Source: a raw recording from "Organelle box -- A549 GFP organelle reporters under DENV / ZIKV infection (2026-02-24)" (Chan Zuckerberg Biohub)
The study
Live A549 human lung adenocarcinoma cells, each well carrying one GFP-tagged organelle marker (MAP4, TOMM70, VPS35, ATG101, RAB11A or PEX3), were imaged in 3D every 6 h under four conditions: two uninfected replicate wells, dengue-virus-infected and Zika-virus-infected. The collection allows organelles and cell state to be compared across conditions.

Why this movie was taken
It is one of 17 uninfected TOMM70 fields (wells A2, B2), to be set beside 9 dengue (C2) and 9 Zika (D2) fields. It was not chosen for what it shows. Left: GFP-tagged TOMM70 (mitochondrial outer membrane), spinning-disk maximum projection that may not span the whole cell depth; gamma 0.7, fixed contrast, brightest parts can saturate. Right: label-free phase reconstructed from brightfield, one plane, same field. 0.352 µm per pixel. Only 4 frames, at 0, 6, 12 and 18 h after the first; cells can move, divide or detach unseen between them. No correction for bleaching, drift or focus was added. Fields of one well may overlap and are not independent replicates.

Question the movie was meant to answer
Without virus, what do the mitochondrial marker's distribution and brightness, and the cells' number, shape and spread, look like over 18 h, and does anything change?

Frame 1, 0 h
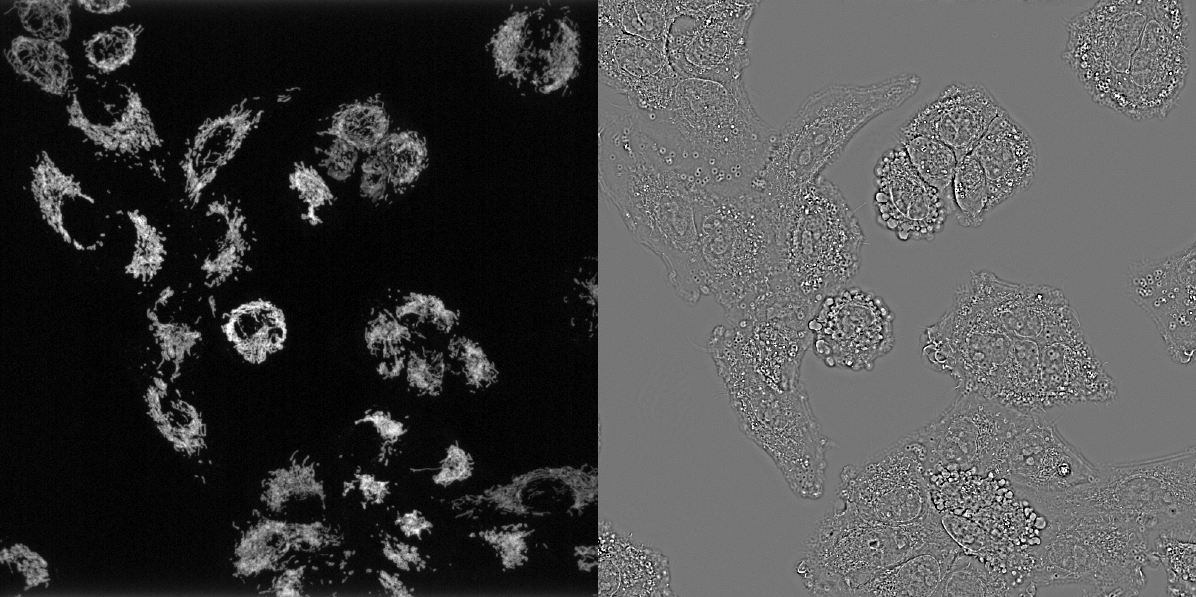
These A549 cells are epithelial cells of lung tumour origin, growing as spread islands with free substrate between them. GFP-TOMM70 marks the mitochondrial outer membrane, where TOMM70 receives chaperone-bound precursor proteins for import. It therefore reports where mitochondria are and how they are shaped, but not their membrane potential or respiration. Mitochondria normally travel along microtubules and continually fuse and divide. In other work, dengue and Zika viruses alter this balance, and TOMM70 also takes part in antiviral MAVS signalling. This uninfected field shows how much the cells vary without virus.

At the start, most cells keep their mitochondria close to the nucleus, as rings or one-sided crescents of short rods and tubules, with only scattered ones reaching the thin periphery. An elongated cell aligns its tubules along its long axis, probably following its microtubules. Cells already differ: flat, spread cells adjoin compact clusters, and a few cells are covered in round, refractile bodies, either surface blebs or vesicles and droplets. One such rounded cell has the brightest signal, perhaps because its mitochondria are packed into less area, yet they remain tubular around a dark nuclear space. That argues against advanced death but leaves stress, early death or poor attachment possible. No cell shows a clear mitotic figure.

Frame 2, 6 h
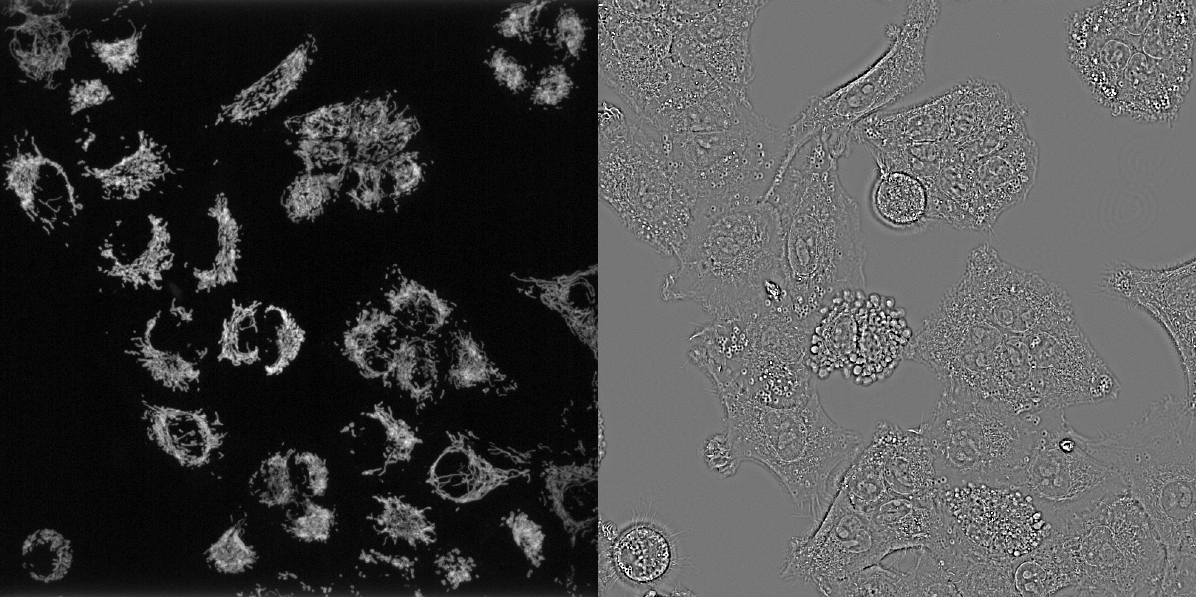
The cells are dividing at several places and spreading, so covered substrate rises from about 61% to 71%. The bright, bleb-covered cell has become two touching cells with mitochondria in opposing crescents on their outer sides. Their combined TOMM70 signal equals the parent's within a few per cent, as expected if division shared existing mitochondria between daughters, though the split fell between frames. This makes early death, raised earlier, unlikely for that cell. Both daughters are bleb-covered; single blebs typically retract in 1–2 minutes (PMC4632591), so if these are blebs, the blebbing state rather than each bleb has persisted or returned.

Other divisions have probably finished too. A separate two-cell group at the field's edge now has four nuclei, each with its own smaller mitochondrial mass and little more total signal. The compact four-cell cluster has flattened and now holds about six cells.

Two cells are smooth and spherical. The one near the lower edge has thin fibres radiating to the substrate, probably retraction fibres, and a dim mitochondrial ring around a dark centre. That suggests mitosis, with the spindle region excluding mitochondria, but no chromosomes are resolved. The other sits where a bleb-covered cell was and is probably that cell; mitochondria fill it without a clear ring.

The elongated cell has moved about 27 µm from its neighbours, trailing a thin tail. Mitochondria stay tubular without general fragmentation.

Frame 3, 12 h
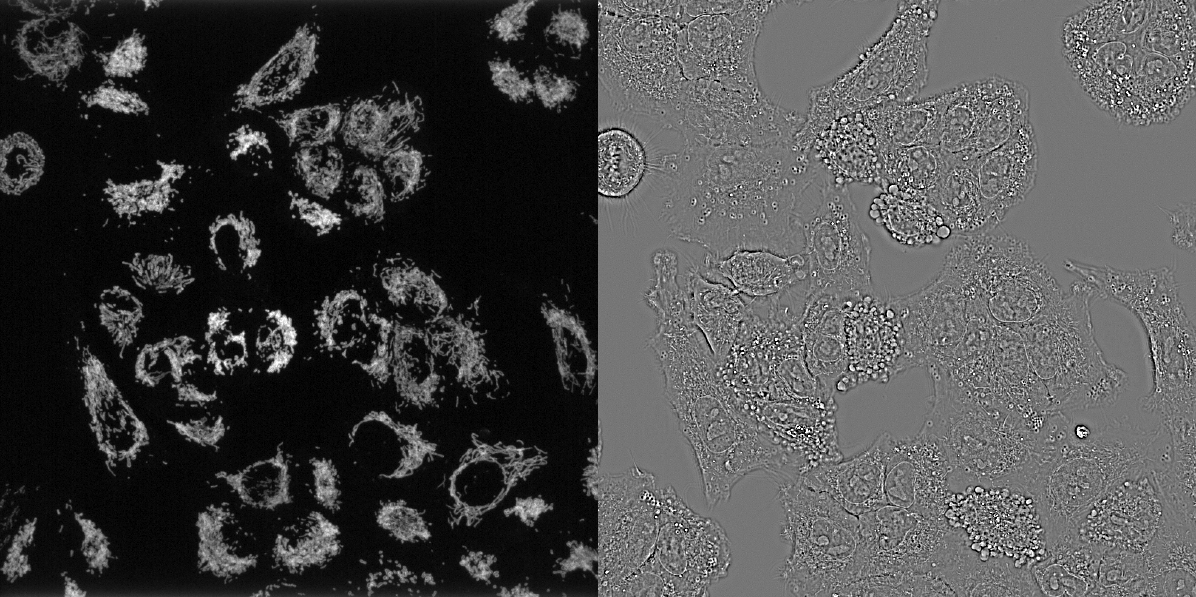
The population is still dividing, and both spherical cells from 6 h now look to have been mitotic. Where the smooth sphere sat beside the cluster there are two bleb-covered cells, probably its daughters, each with a compact, bright mitochondrial mass. Near the site of the sphere with retraction fibres, two spread cells lie with nuclei side by side and mitochondria on their outer sides, a typical daughter arrangement, though their descent was not seen. A new round cell at the opposite edge of the island has retraction fibres, a mitochondrial ring and a central bar, probably a metaphase plate. Its mitochondria still look thread-like, although mitosis commonly fragments them (PMC8595210).

More divisions probably fell unseen beside the first daughter pair, where three spread cells have become six. Two of these are still contracted, one spindle-shaped, and others carry round bodies.

In the first daughter pair, one cell has flattened and exposed its nucleus while the other keeps its round bodies, so that state appears reversible. A cell low in the island that was flat at 6 h is now bleb-covered without evident division, so blebbing need not mark mitosis. The first pair's mitochondria look shorter and clumpier than at 6 h, which may mean local fission or tighter packing; saturation could merge neighbours. Elsewhere mitochondria remain tubular, including long aligned ones in a newly elongated cell, so this is not a field-wide change.

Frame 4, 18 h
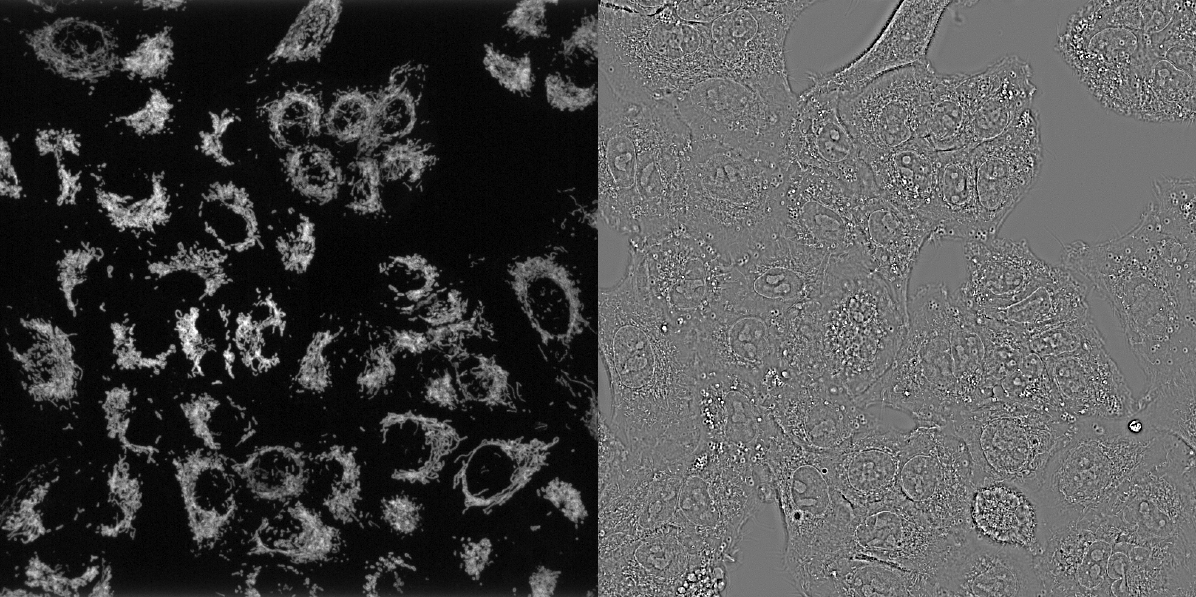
The population keeps filling its free space through division and respreading, with about 90% of the substrate now covered and no field-wide mitochondrial change. Where the round cell with the central bar sat at the island edge, two flattened cells now have neighbouring nuclei and separate mitochondrial patches. They are probably its daughters, which supports the metaphase reading. The other four-cell cluster, which had only spread until 12 h, now has about seven nuclei with smaller, separate mitochondrial masses, so several of its cells have probably divided too. The two bleb-covered cells beside the first cluster have apparently spread, losing their round bodies and loosening their mitochondria into one-sided crescents.

Around the earlier daughter pair, mitochondria have opened from clumps into looped tubules. Packing, or fission later reversed by fusion, fits 12 h better than lasting fragmentation. One probable daughter has spread but keeps round bodies over its centre, so in that cell they may be vesicles or droplets rather than edge blebs. Another bleb-covered cell has apparently flattened again, while the long-lasting one lower in the island has contracted, perhaps approaching mitosis or detaching.

Thus, without virus, mitochondrial layout follows spreading and division, but brightness is not set by shape alone. The first daughter pair stays bright after spreading, and the first cluster stays dim whether compact or flat, so marker level or mitochondrial density probably differs between lineages. Mean brightness over mitochondria barely changes from 12 h.

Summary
These uninfected A549 cells form islands that proliferate and spread. TOMM70 marks the outer membrane of mitochondria, which follow the cells' shape and divisions. At 0 h most cells hold tubular mitochondria in rings or crescents beside the nucleus, with gaps between islands. By 6 h the bright, bleb-covered cell is probably two daughters, their summed marker signal equal to the parent's within a few per cent. A two-cell group has become four cells and a compact four-cell cluster about six. An elongated cell has migrated, and two smooth spheres, at least one with retraction fibres, are probably in mitosis.

By 12 h the sphere beside the cluster has apparently become two bleb-covered cells, three cells beside the first pair have become six, and a new sphere carries a bar resembling a metaphase plate. By 18 h flattened cells occupy these sites, and a second four-cell cluster holds about seven nuclei. Mitochondria around the first pair look clumped at 12 h but looped and tubular at 18 h, which fits looser packing or renewed fusion. One long-lived bleb-covered cell contracts; its fate is unseen.

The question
The movie answers this partly. All four frames show perinuclear, mainly tubular mitochondria, with no field-wide fragmentation or collapse. Cell-covered substrate rises steadily, about 61, 71, 80 and 90%, while cell number by eye grows roughly 1.5-fold, from 35–40 to 55–60. Division contributes much of this, although cells also cross the field edges. The 6 and 12 h frames show temporary rounding and local mitochondrial clumping.

Total marker signal also rises about 1.4-fold, so the mitochondrial population grows roughly with the cells. Mean brightness over mitochondria falls about 8% from 0 to 6 h, then stays flat, whereas cells differ more than twofold. Bright and dim lineages stay so through spreading, although probable mitotic spheres look dimmer than the cells before and after them. Depth coverage, saturation, focus and bleaching limit small comparisons. Four frames of one field cannot give division rates, well-level variation or any viral effect.

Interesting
1. One cell beside the cluster is bleb-covered, then probably a mitotic sphere, then two bleb-covered cells, then two flat ones. Another is apparently flat, bleb-covered, then flat without dividing, so blebbing is not specific to mitosis. One low in the island keeps its round bodies through 12 h and contracts by 18 h. The state may reflect weak adhesion, high contractility or stored vesicles. Reversibility is fairly likely; the cause is unknown. Imaging every few minutes with membrane, lipid-droplet and death markers would help.

2. The probable mitotic cells at 6 h (lower edge) and 12 h are dim despite rounding; the other 6 h sphere has ordinary brightness but is dimmer than its probable parent and daughters. The quick recovery favours mitochondria dispersed through a taller cell, partly outside the projection, over loss of marker, but this is uncertain. Summed full-depth stacks with a DNA label would separate these.

3. A cell low in the island, apparently the same one, keeps long, looped tubules from 6 to 18 h while neighbours have shorter, denser mitochondria. Its likeliest predecessor at 0 h had a compact, brighter mass, so the state may be acquired. This could be a fusion–fission shift, cell-cycle stage or flatter geometry. Confidence is moderate from 6 h and low for 0 h. Tracking with a cell-cycle reporter and photoactivated matrix-GFP fusion assay would test it.

